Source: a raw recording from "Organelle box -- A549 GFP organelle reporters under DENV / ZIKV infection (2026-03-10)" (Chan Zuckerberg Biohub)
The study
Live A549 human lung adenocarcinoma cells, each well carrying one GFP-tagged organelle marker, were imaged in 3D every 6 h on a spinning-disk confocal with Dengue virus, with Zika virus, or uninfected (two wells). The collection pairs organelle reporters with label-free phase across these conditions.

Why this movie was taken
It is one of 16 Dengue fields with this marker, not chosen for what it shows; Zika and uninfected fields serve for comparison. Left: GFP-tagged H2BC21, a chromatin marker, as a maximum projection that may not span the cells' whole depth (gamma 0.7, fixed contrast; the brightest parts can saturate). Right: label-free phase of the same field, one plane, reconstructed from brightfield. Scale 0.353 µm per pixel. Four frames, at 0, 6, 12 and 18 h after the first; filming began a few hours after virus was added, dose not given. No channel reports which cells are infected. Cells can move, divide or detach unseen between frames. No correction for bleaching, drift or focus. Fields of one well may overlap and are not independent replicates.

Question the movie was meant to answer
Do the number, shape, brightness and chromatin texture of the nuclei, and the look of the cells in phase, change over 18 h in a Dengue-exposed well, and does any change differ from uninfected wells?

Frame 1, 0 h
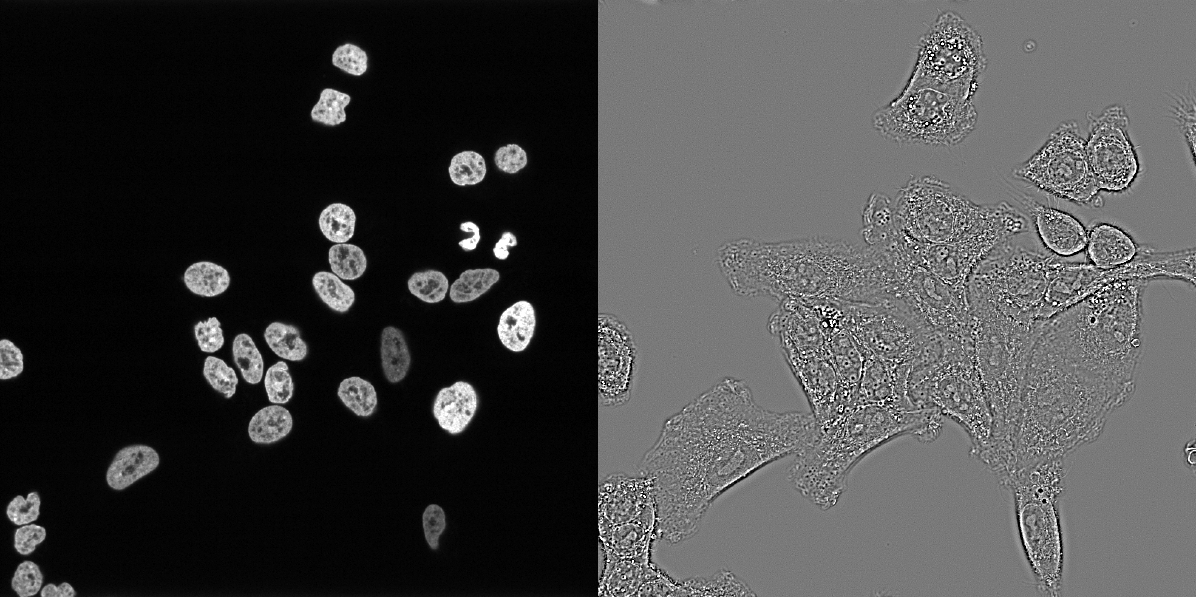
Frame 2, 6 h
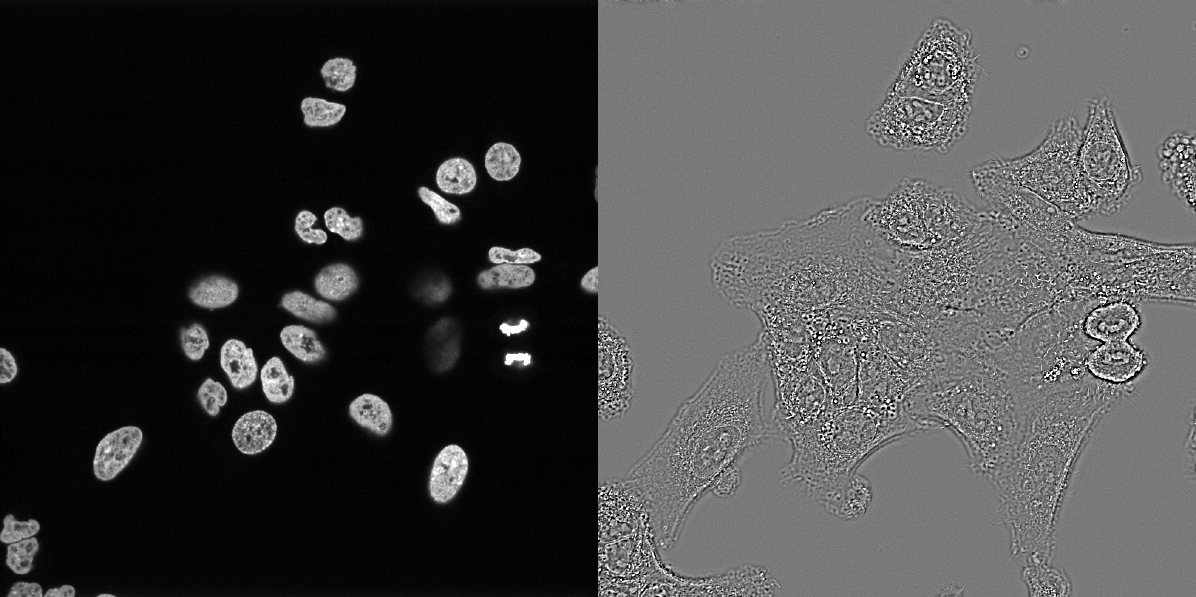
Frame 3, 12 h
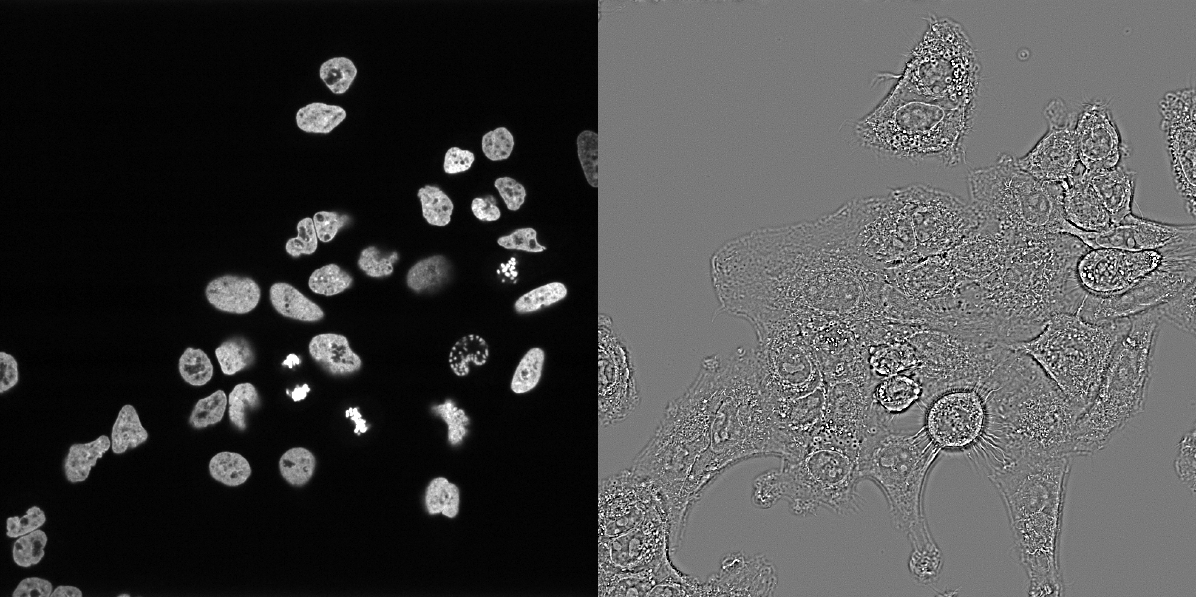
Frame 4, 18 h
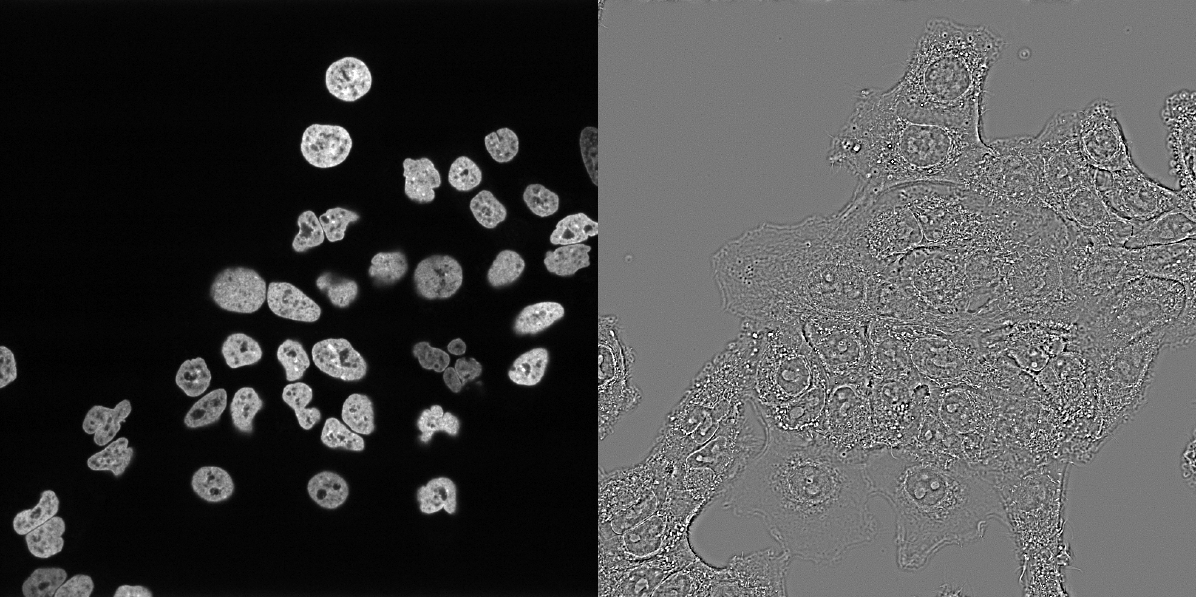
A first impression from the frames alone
A cell with chromatin beaded on the nuclear rim gives way to several unequal, decondensed nuclear bodies, possibly a mitosis that failed without rounding. Seen: at 12 h the chromatin forms discrete beads along a horseshoe rim around a nearly empty interior, in a cell that is still spread. At 18 h the same area holds a handful of dim, smooth-rimmed bodies with open chromatin. The weak nucleus there at 0 h supports one lineage, although six hours are missing between views. Inference: prophase followed by multipolar segregation or mitotic slippage fits best, because decondensed bodies are not expected from apoptotic fragments. Two other readings remain. The rim beading may resemble the known ring/necklace stage of apoptotic condensation, here stalled or survived, or a lobed interphase nucleus may have fragmented without mitosis. The nearby cell that rounded up on retraction fibres gave two ordinary nuclei. A testable guess is therefore that cells unable to round in the crowded island missegregate more often. Satellite bodies in uninfected wells mean virus need not be involved.

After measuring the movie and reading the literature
Beaded dividing nucleus replaced by four unequal nuclei
In one cell, chromosomes that look ready for division at 12 h are replaced by four unequal, healthy-looking small nuclei at 18 h, as known faulty cancer-cell divisions can leave, but the division was not filmed and similar beaded nuclei occur without virus.

What could not be tested comes first: nobody saw this cell divide. There is one event, six hours separate the views, and no marker shows spindle, membrane, caspase or virus.

The two ends are real. At 12 h one nucleus in the Dengue-exposed field is resolved into about 26 beads, 65% near the rim of a kidney-shaped outline, in a cell still flat in phase. Its texture is the highest of 37 and nothing is saturated. At 18 h, about 7 µm away, four smooth dim bodies of 108, 73, 53 and 37 µm² share one mean brightness and have open chromatin. Because the horseshoe and the cluster are among the dimmest objects, and the two dimmer nuclei at 12 h appear accounted for at 18 h, one lineage is likely. The link back to 0 h is weaker: two dim nuclei exist at 0 h and two blurred ones at 6 h.

Late prophase is the best reading of the beads. Three uninfected nuclei in well B2 look similar in spread cells. Their fates are less clean than hoped: one was probably replaced by two irregular nuclei, one by two or three lobed pieces, and one by a single nucleus without an identified partner. The Dengue-well nucleus also has more rim beads and an emptier interior than these three, which may reflect a later stage or a shallow projection, and leaves a small place for an apoptotic ring. Against apoptosis, the later bodies are open rather than condensed, and the blebbing pair in another movie looks different.

An abnormal mitotic exit is therefore likely, but its kind is open: multipolar division, micronucleated daughters and slippage are not separable. Summed signal does not help, since controls ranged from 0.59x to 1.49x around this cell's 1.56x. A phase gap between two pairs of bodies hints at two daughters but may be a nuclear border.

The claim of mitosis without rounding is not supported, because prophase precedes rounding. Crowding as a cause was not tested, and rounded mitoses occur in or beside the same island. Dengue cannot be implicated; lobed or satellite-bearing nuclei also occur in uninfected and Zika wells.

Such outcomes are known. In HeLa H2B-GFP, 29 of 39 tripolar and all 16 tetrapolar mitoses gave multinucleated cells (PMC2851613), and DENV-2 has been reported to raise multipolar spindles in HeLa (PMC5303270). The record reports none of this and has no paper. What remains is one more probable example.

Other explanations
1. Apoptotic ring/necklace, stalled or survived: 5-6%. For: rim beads above the three controls. Against: bodies at 18 h are dim and open; the one blebbing, condensed pair seen for comparison (uninfected A2, 18 h) has solid chromatin with surrounding haze and blebs in phase, unlike this cell. No caspase marker.
2. Mitotic slippage in one undivided cell: about 15%, included in the best explanation. For: four bodies touching in one place, no proven cell border. Against: at most 6 h for arrest and exit.
3. Interphase fragmentation of a lobed nucleus: 3%. Against: condensed beads at 12 h.
4. Different cell moved in, or projection overlap of several cells: about 10%. Against: all four bodies equally dim and the dimmer neighbours accounted for.
5. Dengue-caused: cannot tell. No infection marker; n = 1; published DENV-2 multipolar spindles make it possible.
6. Crowding prevents rounding: not tested. Rounded mitoses occur in or beside this island at 0, 6 and 12 h, one adjacent.

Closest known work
Nearest: PMC2851613 (opened). HeLa H2B-GFP time-lapse; 29/39 tripolar and 16/16 tetrapolar mitoses gave multinucleated cells, some with unequal small nuclei. Same: histone reporter, unequal multiple nuclei after mitosis. Differs: HeLa, hydroxyurea study, mitoses seen. Left as new here: only one A549 example in a Dengue-exposed well, with the mitosis unseen.
PMC5303270 (opened): ZIKV, and DENV-2 in HeLa, raise centriolar foci, multipolar spindles and mispositioning. Same: flavivirus and abnormal mitosis. Differs: fixed, stained, infected cells identified.
PMC2289843 (opened): unequal segregation in multipolar mitoses, H2B-GFP HEK293. Differs: other lines, anaphases observed.
PMC13325660 (opened): spontaneous tripolar mitosis, cytokinesis failure and polyploidy, including MCF10A H2B-GFP.
PMC13258745 (opened): peripheral chromosomes at envelope breakdown missegregate more; background only.
PMC4696517 (abstract only): MDCK cells that can neither round nor escape confinement; closest to the crowding guess.

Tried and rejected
Summed fluorescence as DNA content: the rise after 12 h is 1.56x here, 1.49x in the control with two probable daughters, but 0.83x in another control (697 to 281+106+191, blurred) and 0.59x in the third if only the remaining nucleus counts (646 to 379). It is uncalibrated and supports neither ploidy nor lineage.
Texture score as a prophase detector: it also flags rounded mitotic cells and scores a dying pair at 0.25-0.32, so it is not specific; shape and phase decide.
Rim/inner mean: 1.01 here against 0.73 (merged mask), 1.10, 0.75; uninformative.
Two-daughter reading: the phase gap splits the bodies into 157+49 and 106+76, but could be a nuclear border; not claimed.
Phase-correlation drift: implausible shifts, unused.
Projection: maximum projection may not span the depth, so the empty interior and rim bias could partly be a shallow slab, and beads above or below may be missing. It could overlap separate cells' nuclei, but the bodies are mostly side by side. It cannot create the beads or the smooth bodies. Frame 2 is blurred there.
Rates by condition: not computed; few, possibly overlapping fields.

